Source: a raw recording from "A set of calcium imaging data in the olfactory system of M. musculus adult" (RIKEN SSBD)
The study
In vivo two-photon GCaMP imaging of the adult mouse olfactory system, from sensory neuron cell bodies and their axon terminals to mitral/tufted cells, comparing activity during nasal airflow (natural breathing, artificial sniffing or continuous flow) and during odors at several dilutions.

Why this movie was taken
It is one of many odor trials, not chosen for what it shows, and may be uneventful. The mouse is tracheotomized, with artificial sniffing (one cycle per 0.6 s, inferred). GCaMP3 reports calcium in mitral/tufted cells, probably their dendrites in glomeruli (inferred). The odor, inferred from the label 'Hex100', is hexanoic acid or hexanal at 1:100 for 12 s. Onset near 55 s is inferred from other trials and not confirmed here; offset would then be near 67 s. Both panels show the same 302 x 24 µm strip, 0.66 µm per displayed pixel. Top: fluorescence, lightly smoothed. Bottom: dF/F against the 48-53 s mean: black no change, red +30%, yellow +80%, white +150% or more, blue -25%, cyan -50%. It is blurred by 4 µm, without detector-offset subtraction. The 302 frames are 0.093 s apart, each a mean of 3 scans, covering 48.0-75.9 s of an 81 s recording. Motion and bleaching are uncorrected, so shifts or drift can mimic signal changes.

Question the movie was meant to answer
Does calcium in this strip change around the odor period or with the sniff cycle, and if so when, where and in which direction?

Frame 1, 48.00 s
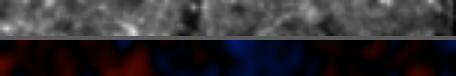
Mitral and tufted cells, the output neurons of the olfactory bulb, are being filmed through GCaMP3, which brightens as calcium enters an active cell. The strip probably cuts through their dendritic tufts in glomeruli, where sensory axons carrying one receptor type release glutamate onto them. Resting fluorescence fits such neuropil: a mottled felt with a few brighter strands, perhaps dendrites, interrupted by dark gaps that could be vessels or unlabelled cell bodies. Single cells cannot be traced.

In other work, airflow alone can drive sensory neurons, partly through their mechanical sensitivity, so these dendrites can carry a sniff-locked rhythm before any odor. Odor adds receptor-specific excitation, while periglomerular and granule cells supply inhibition that can push output cells below baseline. The trial asks which influence the hexyl odorant exerts here, and whether it rides on the 0.6 s sniff cycle.

About 7 s before the presumed onset, the tissue appears to be at its pre-odor baseline. Calcium signal sits slightly above the reference mean in some patches and slightly below it in a broad central stretch, all modest deviations. These may reflect sniff phase or spontaneous activity, but noise or slight tissue movement would look similar, and one frame cannot separate them.

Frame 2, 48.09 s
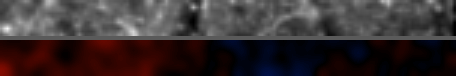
Mitral and tufted dendrites on one side of the large dark gap may be taking on a little calcium together. In under a tenth of a second, the patchy signal there becomes a broader, weakly positive field, still well short of +30%, which fades close to the gap. Beyond the gap, the neuropil stays near baseline or slightly below it.

If this is neural, the likeliest cause is an airflow-driven volley from sensory axons, since odor is not expected for about 7 s. Tufts in one glomerulus share that input and are electrically coupled, so they could rise together, and the gap might mark a border between glomeruli with different drive. GCaMP3 can begin to brighten this fast, though it decays more slowly.

One step this small could still be flicker, and the fine texture also changes slightly, so tissue movement remains possible. A sniff response should return about every 0.6 s on the same side.

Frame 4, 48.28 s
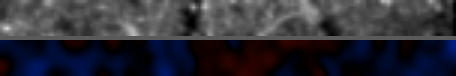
The dendrites on the near side of the gap do not hold their small rise: calcium signal there drops from about 6% above the reference mean to under 2% at 48.19 s and about 3% below it by 48.28 s. Between the gap and the branching process, the neuropil drifts the other way, from about -2% to +2%, too small and brief a change to call a response.

The fall is compatible with the earlier reading of an airflow-driven volley. GCaMP3 lets go of calcium with a half-time of about 0.13 s at body temperature in solution (PMC4630588), so a small transient can be mostly over within 0.2 s. The undershoot is no objection either, because the reference is itself an average over sniffs, and cells driven by each sniff would sit below it between volleys. The branching process, probably a dendrite, flickers in outline at its junction, but the tissue shifts sideways by less than half a micrometer, too little to dim one whole territory and spare its neighbor. A small focus change is not excluded.

One small rise and fall, covering about a third of a cycle, cannot yet be told from chance. A weak sniff rhythm remains the most useful prediction to test.

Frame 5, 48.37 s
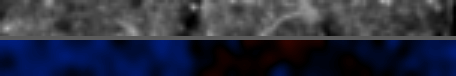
Mitral and tufted dendrites on the near side of the gap now read lower throughout, and the weak rise beyond the gap is gone. The near-side signal has fallen from about 6% above the reference mean at 48.09 s to about 8% below it, in steady steps over three frames, so the change is a trend rather than single-frame flicker.

Calcium being pumped out after an airflow-driven volley would look like this, and the pace is within GCaMP3's reach. The dip stops near the dark gap: the neuropil just beyond it stays within about 1% of its reference. One glomerulus emptying between sniffs while a less airflow-sensitive neighbor stays still would give such a border.

Movement is a weaker explanation. A bright strand on the near side, perhaps a dendrite, dims with its surroundings, but the tissue keeps its place to within a fraction of a micrometer, and a slip out of focus should also dim the neighboring neuropil unless the bulb tilts. Inhibition cannot be inferred from a dip below an average that itself includes sniff-driven activity. A sniff rhythm predicts that the near side recovers around 48.7 s.

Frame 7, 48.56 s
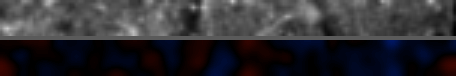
Mitral and tufted dendrites on the near side of the gap come back from their dip. Their signal recovers from about 8% below the reference mean to 4% below at 48.46 s and to baseline by 48.56 s. A sniff rhythm predicted recovery on this side around 48.7 s, so the timing fits, and a new volley of sensory input could be starting to refill these dendrites with calcium. One dip and return, however, is not yet a rhythm.

The neuropil beyond the gap does not share the recovery; it stays within 1% of its reference, and the far dendrites sit about 2% below theirs. The dark gap rises with the near side but by less, as it would if some out-of-focus light from the neighboring tuft spilled into it. The near-side strand brightens with its surroundings while the tissue hardly moves sideways, so nothing here requires movement, although a slight tilt in focus could still contribute. A true volley should now lift the near side above baseline and fall away again before the next sniff, roughly 0.6 s after the first rise.

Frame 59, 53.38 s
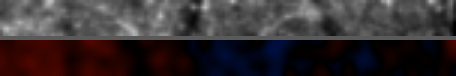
Mitral and tufted dendrites on the near side of the gap follow a steady rhythm around an unchanged pre-odor baseline. Since 48.56 s their calcium signal has risen and fallen once every 0.60 s without missing a beat, between peaks about 3-9% above the reference mean and troughs about 4-9% below. In the latest cycle it is raised at 52.82-52.91 s, low from 53.10 to 53.28 s, and up again by 53.38 s. The period matches the inferred sniff.

Airflow-driven sensory volleys are the best explanation. In other mice, sensory and output neurons lock to sniffing without odor, partly because sensory neurons respond to moving air (PMC7378796). The fall of about 0.2-0.3 s is within reach of GCaMP3. The whole near side swings together, the swing ends at the dark gap, the far edge beats in step at about half the size, and the middle hardly follows, as expected if glomeruli differ in airflow drive.

Tissue movement is a poor substitute: position shows no detectable beat at the sniff period, and a focus change large enough to swing the near side should also disturb the middle. A small focus or blood-volume contribution remains possible. Odor drive should raise the whole cycle.

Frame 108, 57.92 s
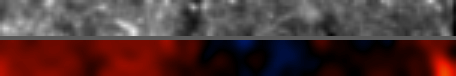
Tissue at the far edge has switched on abruptly, and the near-side dendrites now take up more calcium with each sniff, as expected if odor has recruited their sensory input. The edge stands within a few percent of baseline until 54.95 s, then rises to about 30% by 55.23 s, with its brightest part near 50%. It stays up afterward, pulsing between about 15% and 35%. A step this fast, close to the unconfirmed 55 s onset, probably marks the first odorized sniff reaching a sensitive glomerulus.

The near side follows more gradually: its peaks grow from about 11% at 55.32 s to 16% at 55.88 s and 26-29% from 56.53 s, and by then its troughs stay above baseline. In the latest cycle it climbs from about 7% at 57.46 s to 29% at 57.73 s and is back to 14% by 57.92 s. Each sniff probably adds a pulse of glutamate to calcium not fully cleared from the one before. The strand brightens with its surroundings and keeps its outline, so calcium is the natural reading.

The middle stays about 1-2% below baseline, consistent with glomerular selectivity; inhibition is not established. The neighboring far neuropil is barely above baseline.

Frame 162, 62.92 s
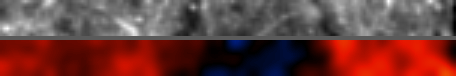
Mitral and tufted dendrites beyond the second dark gap, past the branching process, have joined the response. From about 60 s their calcium rises a little further with each sniff, with peaks growing from 11% at 60.05 s to 23% at 62.46 s and 27% by 62.92 s, and troughs climbing as well. The near side keeps pulsing, with peaks of 33-37% since 59.5 s and troughs near 9-15%; its latest peak is 36% at 62.55 s and its latest trough 11% at 62.83 s. The far edge pulses on at about 14-35%.

The middle neuropil stays at or slightly below baseline, and the borders lie near the dark gaps, as expected if three glomeruli receive different receptor input. The far dendrites peak and turn upward about 0.1 s before the near side in each cycle, a glomerulus-specific latency that shared movement of the tissue would not produce. With outlines preserved, the growing signal is calcium.

Late recruitment may reflect weaker receptor affinity, odor build-up in the nose or slow local-circuit excitation. In other mice, repeated inhalation can make glutamate input itself build slowly, with hexanoic acid among the examples (PMC8059884). The middle dip is too shallow to establish lateral inhibition.

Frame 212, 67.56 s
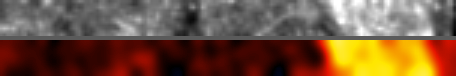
Mitral and tufted dendrites beyond the second gap build calcium sniff by sniff and then surge. Their pulses climb from about 30% at 63.0 s to nearly 50% at 65.4-66.7 s, still dipping between sniffs. After 66.8 s the signal jumps from 45% to 67% within 0.3 s and reaches about 77% by 67.56 s, with almost no dip. The rise fills a sharply bordered band about 70 µm wide, close to the median glomerular diameter of 78 µm (PMC12686850), and its texture remains recognizable, so this is calcium.

The surge begins just under 12 s after the far edge stepped up, about when a 12 s odor pulse should end. The middle, flat during the odor period, lifts by about 8% between 67.2 and 67.5 s, while the near side weakens from peaks of 33% and troughs of 12% to a peak of 24% and about 8% at 67.56 s. Odor accumulation or recurrent excitation could explain the slow climb, and receptor adaptation the near-side decline, but a sudden joint rise fits an off response better. In other mice, glomeruli suppressed by odor can become active when it stops, perhaps through release of odor-evoked inhibition (PMC13066794). Here inhibition is not seen directly, and falling odor concentration or a change in airflow at the valve could act similarly.

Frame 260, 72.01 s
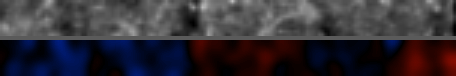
Mitral and tufted dendrites beyond the second gap peak and then clear their calcium. Their signal reaches about 90% at 68.12 s, halves by about 69 s and is at baseline by 71 s, so the surge is a transient that outlasts the presumed offset by about a second. The full reversal fits odor ending near 67 s and argues against drift as its cause.

The middle and the near side exchange signs. The middle peaks at about 17% at 68.12 s and keeps pulsing at 9-13%, while near-side volleys shrink from 14% at 67.93 s to 3% at 69.14 s and then ride below the pre-odor level, with troughs 9-13% down. In other mice, glomeruli driven by an odor are often suppressed after it while others become active (PMC13066794). Adapted sensory neurons, presynaptic inhibition or granule-cell inhibition could lower the near-side airflow drive. Bleaching cannot raise one region while lowering another, and the near side held a flat baseline before odor. Middle pulses trail near-side pulses by about 0.2 s, so they are not simply opposite.

The far edge keeps pulsing as it declines, from about 30% at 67.93 s to 9% at 72.01 s, more slowly than its neighbor. That gradual return points to a calcium response clearing rather than displaced tissue.

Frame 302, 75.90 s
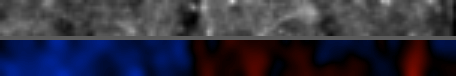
Mitral and tufted dendrites on the near side of the gap still sit below their pre-odor level about 9 s after the presumed offset, yet they keep pulsing once per sniff. Their calcium signal bottoms about 12% down at 75.44 s, climbs to 3% down by 75.71 s, and is falling again by 75.90 s. The swing is about a third smaller than before odor, and its average stays about 7% low with no clear recovery since 72 s. Airflow therefore probably still drives this glomerulus, but more weakly. Sensory adaptation is a good candidate: in other mice, a 30 s odor exposure weakened glomerular responses for minutes through reduced peripheral input (PMC4585128). Lingering inhibition could add to it, and neither is shown here.

The far dendrites stay at or a few percent below baseline, with no rebound, confirming that their large response has ended, and the far edge has returned nearly to baseline. The middle remains weakly positive, at about 0-5%, and is fading from its post-odor rise, its pulses still trailing those of the near side by about 0.2 s. Slow bleaching could deepen the near-side deficit slightly, but cannot explain the shrunken pulses or the opposite sign in the middle.

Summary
Mitral and tufted dendrites collect glutamate from sensory axons in glomeruli, each serving one receptor type. GCaMP3 reports the resulting calcium, while local inhibition and clearance shape it. Before odor, near-side dendrites pulsed once every 0.60 s by about 13% from trough to peak, with a weaker matching pulse at the far edge; airflow drive is the likely cause.

From 55.0 s the far edge stepped up to about 30% within 0.3 s and stayed up, pulsing. Near-side pulses grew over the next cycles to 33-37% between 59.5 and 62.6 s, then shrank to 24% by 67.3 s. The far band joined from about 60 s, built up to pulses near 50%, then surged after 66.8 s to 90% at 68.1 s and was back at baseline by 71 s.

The middle barely changed during the odor, rose with the end of the surge to about 17% at 68.1 s, then faded. The near side fell below its pre-odor level and stayed about 7% low. The far edge declined gradually to near baseline.

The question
Yes: calcium changes both around the odor period and with the sniff cycle. It rises abruptly at the far edge at 55.0-55.2 s, within about a second on the near side, and from about 60 s in the far band. Near 67 s, about 12 s after the first step, the far band and the middle rise while the near side falls. Three repeat trials show the same sequence, with one shifted as a whole by about 0.8 s, which supports a 12 s pulse near 55-67 s without recording it.

The 0.60 s rhythm is clear on the near side before, during and after odor, at the far edge throughout, in the far band during its response, and in the middle mainly afterward. It is regional, differs in timing between regions and has no matching sideways movement, so most of it is probably calcium. Without a sniff trace its exact phase is unknown, and a small focus or blood-volume contribution is not excluded. Decreases after odor do not by themselves establish inhibition.

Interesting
1. The far band surges and the middle rises as the odor should be stopping. In other mice, off responses may reflect release from odor-evoked inhibition (PMC13066794). The timing is fairly sure, because it repeats; the cause is not. Relief of overdriven sensory neurons or a flow change at the valve could mimic it. Recorded valve times, odor pulses of several lengths, blank trials and imaging of sensory terminals would separate these.

2. Neighboring tissue follows different clocks: the far edge steps up within one sniff, while the adjoining band needs about 5 s to begin and keeps building. They could be two glomeruli with different receptor affinity, or different cell types. The timing difference is sure, the cause unknown. Glomerular mapping, cell-type-specific GCaMP and a dilution series would test it.

3. Near-side dendrites end low, with sniff pulses about a third smaller than before odor. Sensory adaptation could lower airflow drive; inhibition could too. The drop is fairly sure, because it recurs in the repeats after a flat pre-odor baseline, but the mechanism is open. Longer recovery, airflow pauses, a calcium-insensitive reference fluorophore and blocking GABA-B receptors would test it.

